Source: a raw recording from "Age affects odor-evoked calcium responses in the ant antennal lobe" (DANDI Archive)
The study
The authors image the antennal lobe of living clonal raider ants (Ooceraea biroi, clonal line B) during odour stimulation, and ask whether odour coding differs between ants about two weeks old (nurse-like) and about two months old (forager-like).

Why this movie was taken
It is one of many recordings covering five general odorants, two alarm pheromones and solvent, with odours at 3% or 48%. This is a 60-day-old worker given 48% propionic acid, a general odorant, triggered from 2.4 to 7.4 s. GCaMP6s reports calcium in Orco-positive olfactory sensory axons in the glomeruli. Two-photon, right lobe; up is lateral, right anterior, though the picture may be rotated or mirrored. Top row: mean of 4 planes 25-70 µm deep; bottom: 4 planes 85-130 µm deep; glomeruli outside these planes are missed. Left: fluorescence, contrast set separately per row. Right: dF/F against the first 3 volumes, dark grey for none, brighter for a rise, black for a fall. 40 volumes, 1.21 s apart, 0-47.18 s; 0.385 µm per pixel. Planes were aligned in x and y only; depth shifts can cause flicker or lobe-wide mottling, and bleaching slow dimming. It was not chosen for its content and may be uneventful.

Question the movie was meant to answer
Does calcium in the imaged glomeruli change around the propionic acid stimulus, and if so where, when and for how long?

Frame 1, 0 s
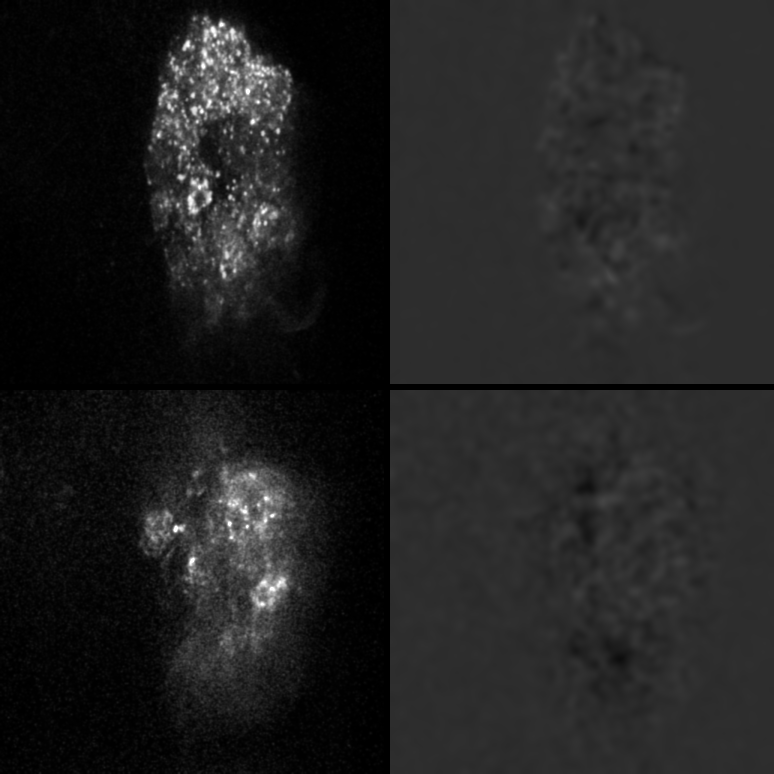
The antennal lobe is the ant's first olfactory relay. Axons of Orco-positive sensory neurons arrive from the antenna and sort by receptor type into glomeruli, the knots of neuropil where they synapse onto projection neurons and local interneurons. In insects generally, an odorant that opens the receptor-Orco channels makes these neurons spike, and calcium enters their terminals and triggers transmitter release. GCaMP6s sits in those axons, so it reports sensory input rather than the lobe's output, with a decay that outlasts the calcium itself. The coming propionic acid pulse asks which glomeruli this acid recruits. In other insects many acids are sensed by ionotropic receptors that use Ir8a instead of Orco [PMC12193925], so a sparse response or none is plausible. In a jumping ant, however, some Orco-positive neurons also express Ir8a [PMC11160473], so some acid input might still reach labelled axons.

For now the lobe is at rest, more than 7 s before the pulse should end and about 2.4 s before it starts. Resting GCaMP outlines a densely punctate shallow neuropil around a poorly labelled core, with a few ring-like glomeruli toward the medial side, and a handful of distinct glomeruli at depth. Their resting brightness reflects axon density and sensor level as much as activity. The dF/F is nearly flat; small dark patches at depth are dips within a baseline that includes this volume, probably slight tissue movement rather than inhibition.

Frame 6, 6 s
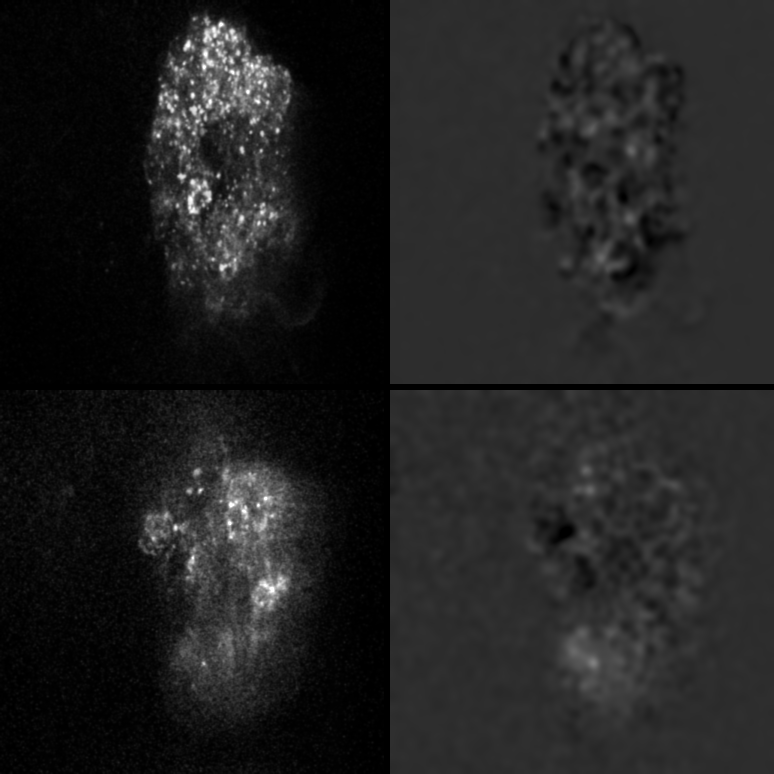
By 6 s, more than 3 s into the propionic acid pulse, no glomerulus shows a convincing calcium rise. A strongly driven sensory glomerulus should brighten as a whole and stay bright: in this ant's ethylpyrazine recording, a deep anterior glomerulus begins to fill at about 5 s and roughly doubles. Here the shallow lobe instead breaks into intermingled gains and losses from about 4 s, although part of that contrast arises because the first three volumes define the baseline. An anteromedial ring-like glomerulus dims by about a tenth along one crescent, and its medial neighbour at the lobe's tip brightens at 4 s and is back at baseline by 5 s. That suggests tissue shifting in depth, possibly because the ant moved when the odour arrived, though the movie cannot show the cause.

At depth, the posterior glomerulus and its neighbouring bright punctum dim from 4 s to 6 s, while puncta just lateral to them brighten. Suppressed firing or presynaptic inhibition could lower calcium in these axons, but the paired gain and loss fits displacement better. The diffuse medial brightening at 6 s also appeared at 2 s, around pulse onset, and had gone by 4–5 s, so it is not a sustained odour response. Weak Orco-dependent input could still be hidden by this movement.

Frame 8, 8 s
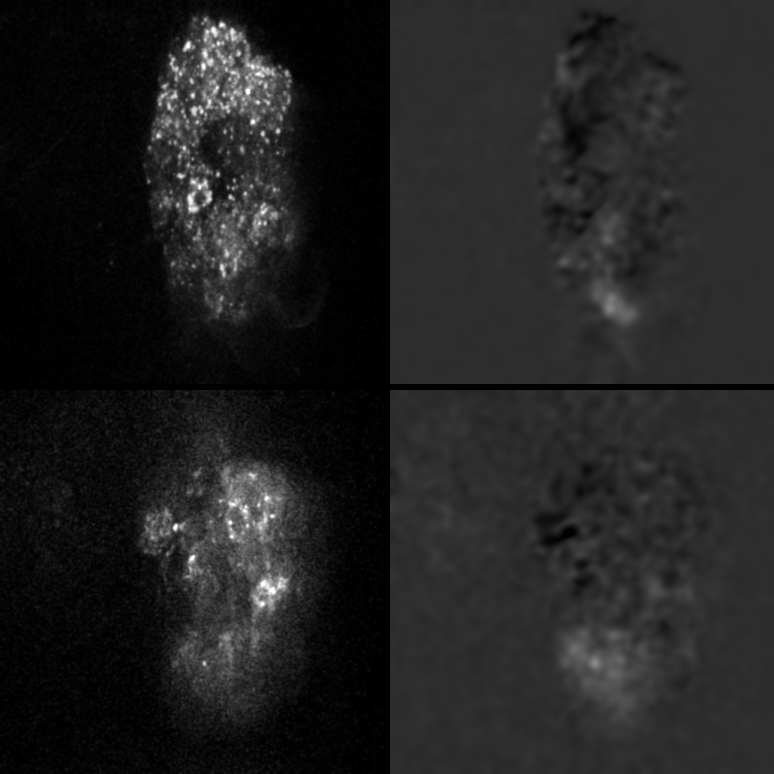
The odour valve closed at about 7.4 s, and the most conspicuous gain is at the medial tip of the shallow lobe. A compact patch of Orco-positive terminals there rises at 7 s and strengthens slightly by 8 s, while the mixed gains and losses seen at 6 s largely settle. If real, it would mean calcium entering one or a few medial glomeruli, and the timing would fit: in this ant's ethylpyrazine recording the first sensory input shows at about 5 s and is still growing at 8 s. But the same tip flickered on and off at 4 s, and it also brightens while ethylpyrazine is given, so it is not specific to this acid. Dark bands along the posterior and lateral margins show that the tissue has not fully realigned after the largest single shift of the stimulus period, between 6 and 7 s.

The deep medial glow is less convincing: it weakens at 7 s and returns at 8 s, faster than GCaMP6s would be expected to clear and refill, so depth shifts probably dominate. The striped dark marks at the deep posterior glomerulus likewise suggest displacement rather than inhibition. The bright ring-like shallow glomerulus stays steady. Whether the medial patch persists and decays smoothly will help decide.

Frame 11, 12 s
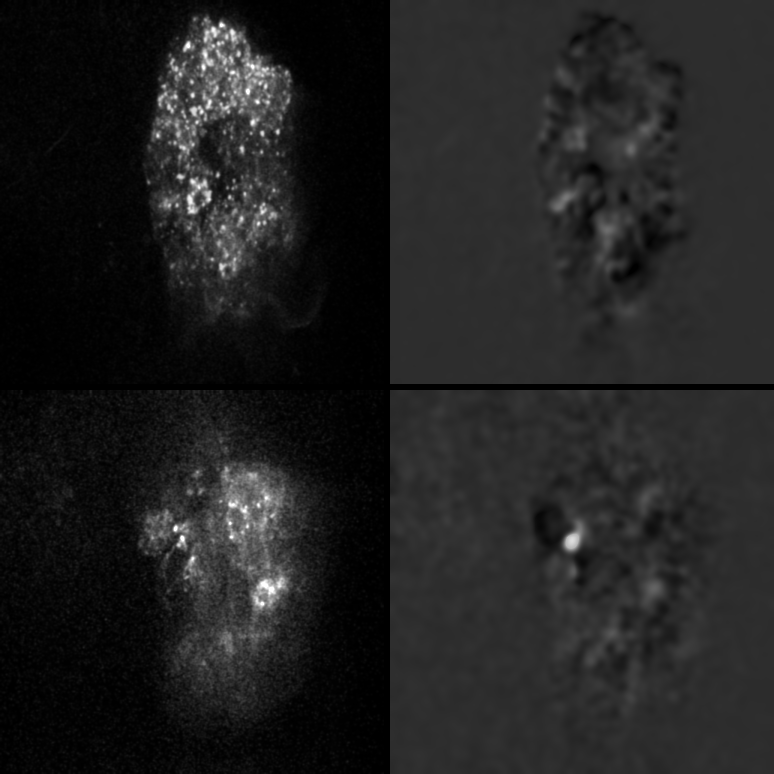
The sensory input suspected at the shallow medial tip does not hold up. Orco-positive terminals there fall almost to baseline within one volume, between 8 and 10 s, leaving only a faint trace. After a real calcium load, GCaMP6s would probably have faded more gradually, so tissue displacement is now the better reading. The deep medial glow weakens over the same period and is largely gone by 12 s.

At depth, a second bright punctum appears about 4 µm from the resting one at the anteromedial edge of the posterior glomerulus, brightening from 10 s to more than twice its starting level by 12 s, after the valve has closed. It could be calcium rising in a few axon terminals. However, the adjoining glomerulus, already dim, darkens a little further as it grows, and thin axon-like strands become visible just medial to it. No such punctum appears in this ant's other propionic acid recording. Axons sliding into the imaged planes explain this better than odour input. A small streak posterior to the shallow ring-like glomerulus also brightens from 11 s, and renewed mixed gains and losses in the shallow lobe suggest continuing movement. No whole glomerulus shows a convincing propionic acid response.

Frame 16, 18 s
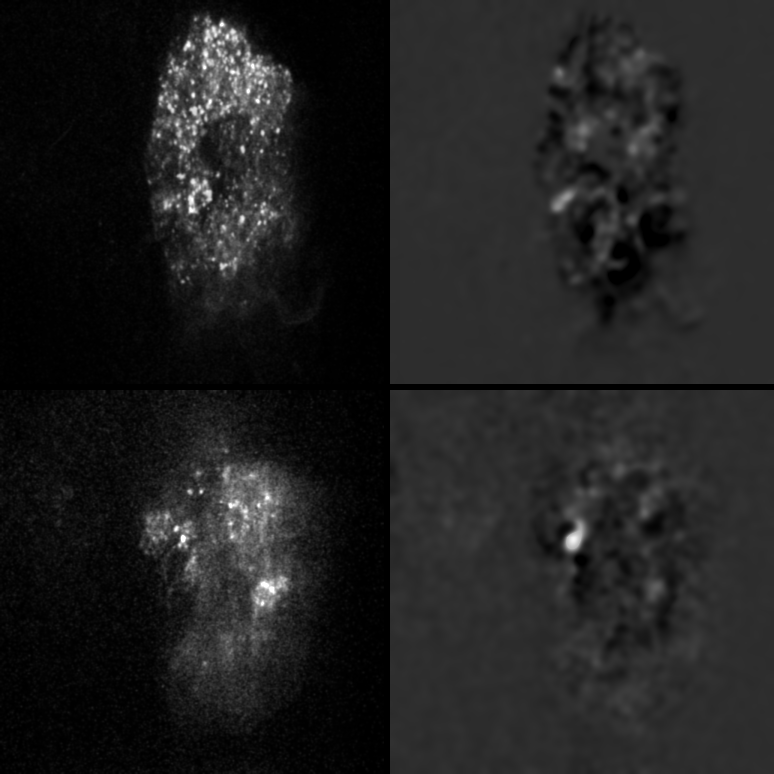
The lobe is still drifting, and more than 10 s after the valve closed no whole glomerulus has filled with calcium. The Orco-positive terminals at the shallow medial tip brighten again by 17 s, then drop below baseline at 18 s. That reversal within one volume is probably too fast for GCaMP6s and weakens the earlier input reading further. Nearby anteromedial neuropil darkens progressively in crescents, losing about a quarter of its signal, and the thin curved process at the lobe's edge develops a paired bright and dark outline, as a shifted structure would. Together these favour displacement, probably with some tilt, over inhibition.

The deep punctum beside the posterior glomerulus stays bright and extends laterally, while the strands medial to it fade. Its plateau alone does not exclude calcium, because in this ant's ethylpyrazine recording a driven glomerulus also stays bright long after the pulse. Terminals resting in a new plane still fit better, since the neighbouring structures changed with it. The small streak posterior to the shallow ring-like glomerulus also persists, probably for the same reason.

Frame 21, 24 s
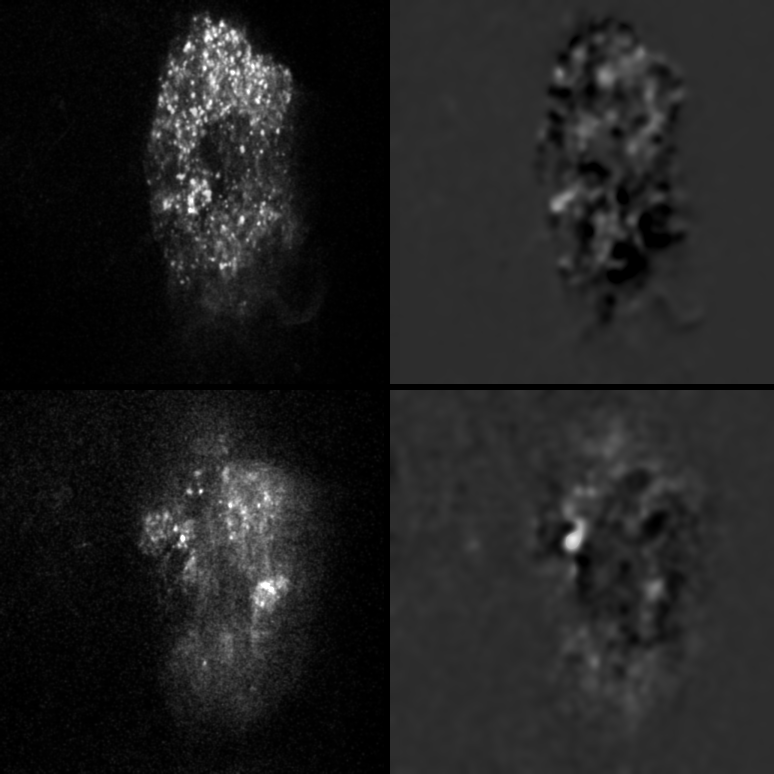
In the shallow anterolateral neuropil, Orco-positive terminals begin a slow gain at 19-24 s, 12-17 s after the valve closed. A faint streak about one glomerulus long gains roughly 10-20% by 24 s, and a smaller spot lateral to the core brightens with it. In this ant's other propionic acid recording the same site brightens from about 10 s, so sensory input is a serious possibility despite the late start here. Moving tissue could also bring brighter terminals into view.

The lobe around it still swings between positions. The dark crescents in the shallow anteromedial neuropil shrink at 19-21 s, then return in nearly the same places by 22-24 s. Terminals being inhibited afresh would be unlikely to reproduce so detailed a pattern, whereas tissue returning to an earlier plane would. The two depths do not move as one block: the shallow medial tip brightens briefly at 21 s while the deep medial neuropil is slightly dark, and at 24 s a diffuse glow spreads over the medial and lateral parts of the deep stack. Muscle contraction or haemolymph pumping could drive this, though no cause is visible.

The deep punctum beside the posterior glomerulus persists, only losing and regaining its lateral extension with the swing, which favours displaced terminals.

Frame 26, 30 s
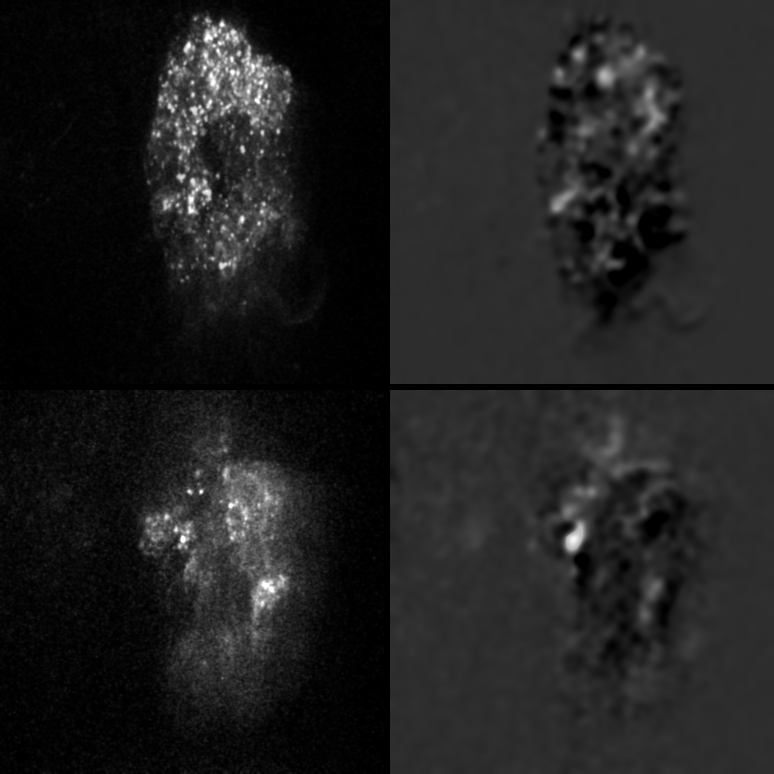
The shallow anterolateral terminals keep brightening while the lobe around them settles, 18-23 s after the valve closed. Their streak reaches about a third above baseline by 30 s, and the spot lateral to the core strengthens too. A steady climb at one site while the lobe is comparatively still is more like accumulating calcium than the earlier flicker, and this ant's ethylpyrazine recording shows no gain there. Yet the puncta inside the patch are also partly rearranged, so terminals entering the plane remain possible.

The dark crescents in the shallow anteromedial neuropil hold nearly the same shape from volume to volume, as tissue sitting in a new plane would. The diffuse deep medial glow vanishes between 24 and 25 s, and that neuropil is below baseline by 27 s, too abrupt for GCaMP6s decay. Total shallow signal stays steady, so bleaching explains little of this.

The deep anterior glomerulus gains a narrow streak along its medial side, and a thin curved rim sharpens at the lateral edge of the deep lobe by 29-30 s. Both look like edges brought into focus rather than whole glomeruli filling. The punctum beside the posterior glomerulus persists.

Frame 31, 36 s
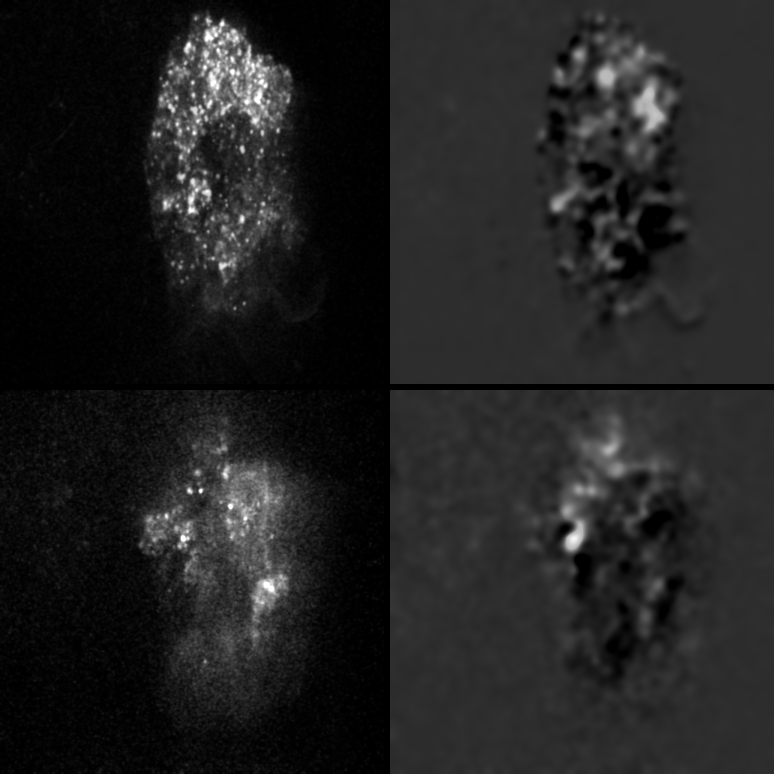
Orco-positive terminals in the shallow anterolateral neuropil now give the largest gain in the shallow lobe, 24-29 s after the odour valve closed. Their streak widens into an irregular patch about the size of a glomerulus (roughly 14 µm), and its fluorescence climbs from about 1.2 to 1.5 times baseline between 30 and 36 s. The start is late and the climb slow for a 5-s pulse. But a patch of similar size grows at the same site in this ant's other propionic acid recording and not in its ethylpyrazine one, although the lobe drifts in all three. Slow input linked to the acid, for example from lingering vapour, is therefore plausible. Against it, the puncta within the patch have changed pattern more than elsewhere in the lateral lobe, as newly exposed terminals would.

Movement certainly continues. In the deep stack, a chain of spots lateral to the persistent punctum and the curved rim at the lateral edge sharpen by 36 s, while the streak beside the deep anterior glomerulus weakens; the chain also sharpens late during ethylpyrazine, so it is not tied to this acid. The shallow medial tip still flips between darker (30, 34 s) and partly recovered (31, 35-36 s), too fast for GCaMP6s. The dark anteromedial crescents hold their shape.

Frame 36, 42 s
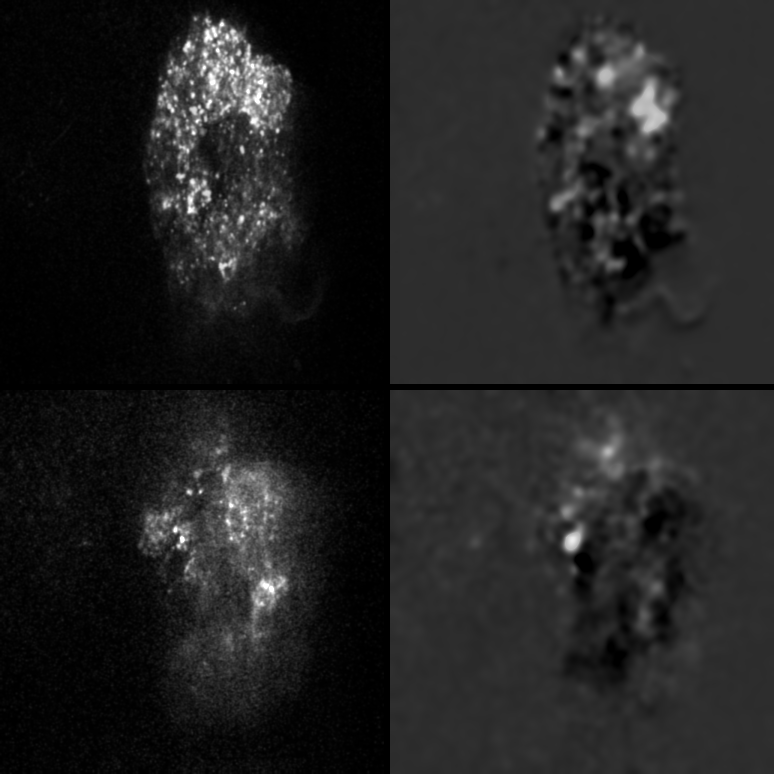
Orco-positive terminals in the shallow anterolateral neuropil approach a plateau 30-35 s after the valve closed. Their patch reaches about 1.6 times baseline by 42 s, filling part of one rounded, glomerulus-like area. Sustained firing could keep calcium raised: the ethylpyrazine-driven glomerulus in this ant also remains about twofold bright at this time. A fixed irregular outline beside unchanged dark crescents still allows terminals resting in a new plane, so the patch is a candidate for acid-linked input rather than proof of it.

At depth, the chain of spots lateral to the persistent punctum fades somewhat and the punctum becomes more compact, while the shallow patch grows. One rigid tilt would not be expected to raise lateral structures at one depth and lower them at another. Either local deformation or real calcium in the shallow terminals is needed.

The deep medial neuropil glows in streaks at 40 s, then falls below baseline by 41 s. GCaMP6s in sensory terminals would probably not clear that fast, so this is likely another brief depth shift.

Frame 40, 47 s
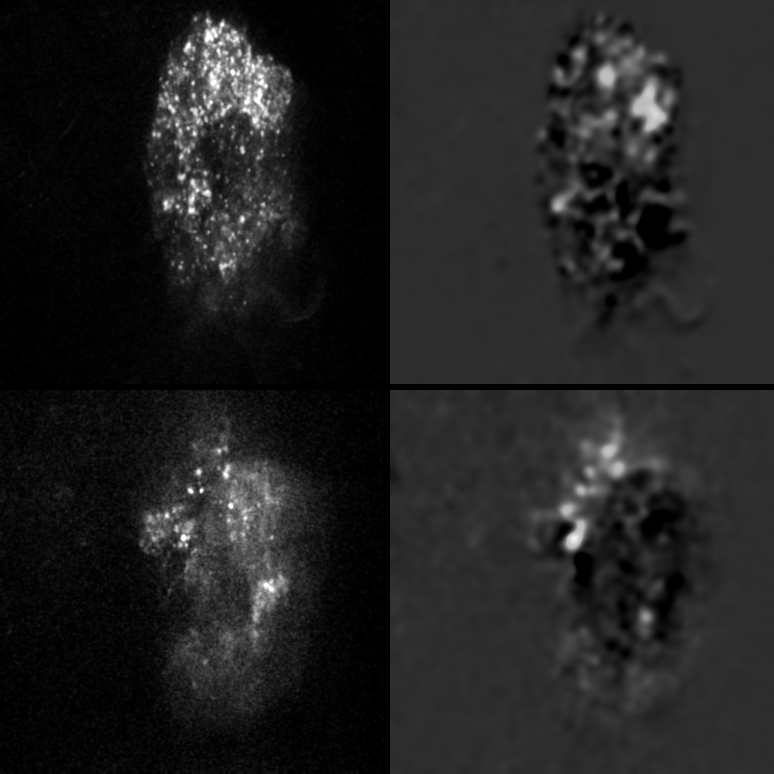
The antennal lobe ends the recording with its shallow anterolateral patch still bright, about 1.6 times baseline some 40 s after the valve closed. The patch barely changes while the shallow dark crescents deepen slightly and the deep medial neuropil recovers from below baseline to a faint glow. Its independence from these shifts is compatible with calcium held high in Orco-positive terminals, though local deformation could leave it equally steady.

The deep chain of puncta lateral to the persistent punctum, which had partly faded by 42 s, returns and is strongest at 46-47 s. A rise this gradual could be spontaneous firing in a few axons. However, the puncta sharpen at sites like those seen at 36 s, and the persistent punctum stretches laterally as they do. A similar chain also appears in this ant's ethylpyrazine recording, so axons moving back into an earlier plane explain it better.

Overall, the movie shows no prompt whole-glomerulus response during or just after the pulse. The slow anterolateral gain, repeated in this ant's second propionic acid recording and absent with ethylpyrazine, is the best candidate for Orco-positive input, but movement keeps it uncertain. Weak responses masked by movement, glomeruli outside these planes and acid sensing in unlabelled neurons all remain possible.

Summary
Orco-positive sensory axons carry odour input from the antenna into the glomeruli, and GCaMP6s reports calcium in their terminals. At 0 s the lobe rests: punctate, partly ring-like shallow glomeruli surround a poorly labelled core, and several distinct glomeruli lie deeper. During the propionic acid pulse (2.4-7.4 s), no glomerulus fills and holds a calcium rise; intermingled gains and losses appear from about 4 s. The shallow medial tip flickers at 4 s and brightens at 7-8 s with the deep medial neuropil, but is nearly back at baseline by 10 s.

A deep punctum beside the posterior glomerulus brightens from 10 s and persists to the end. Shallow anteromedial crescents darken by 18 s, partly recover at 19-21 s, then stay dark. A shallow anterolateral patch grows from about 19 s, reaches 1.5 times baseline at 36 s and holds about 1.6 times to the end. A deep chain of puncta sharpens at 36 s, partly fades by 42 s and returns by 47 s. Uneven tissue displacement explains most of this, but perhaps not the anterolateral patch.

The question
The movie answers only partly. It shows no prompt propionic acid response in a whole glomerulus. The assay can show one: in this ant's ethylpyrazine recording a deep anterior glomerulus starts to fill at about 5 s, doubles, and stays bright to the end.

The best candidate is the anterolateral patch, clearest in the 36 and 42 s frames. It rises slowly, long after the valve closed, over about one glomerulus. A patch at the same site grows from about 10 s in this ant's other propionic acid recording and is absent with ethylpyrazine, which favours acid-linked input. Its puncta also change pattern while tissue moves, so displacement is not excluded. The medial gain in the 8 s frame is a weaker candidate: it flips within single volumes and also occurs with ethylpyrazine. The deep gains in the 12 and 47 s frames fit axons shifting planes. Weak, masked or unimaged responses remain possible.

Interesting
1. A shallow anterolateral patch brightens slowly and stays bright in both propionic acid recordings from this ant, starting earlier in the other one. Lingering acid, sustained firing or a repeatable shift could each produce this. Some Orco-positive neurons of a jumping ant also express the acid-linked co-receptor Ir8a [PMC11160473, PMC12193925], so labelled axons might carry acid signals. Confidence in real calcium is moderate to low. Solvent trials, denser depth sampling and a calcium-insensitive marker would test it.

2. The lobe moves repeatedly, most of all between 6 and 7 s, and does not return to its starting position. Odour might trigger muscle contraction or haemolymph pumping, or the preparation may simply relax; similar drift accompanies ethylpyrazine. The movement is fairly certain, its cause unknown. Filming the ant during odour and solvent trials would separate these.

3. Some shallow glomeruli look ring-like around darker centres. Sensory terminals may concentrate at the rim, as reported in honeybees, leaving the centre to other neurons. Confidence is moderate, since single planes are averaged here. High-resolution stacks with synaptic and projection-neuron labels would show whether input is segregated.

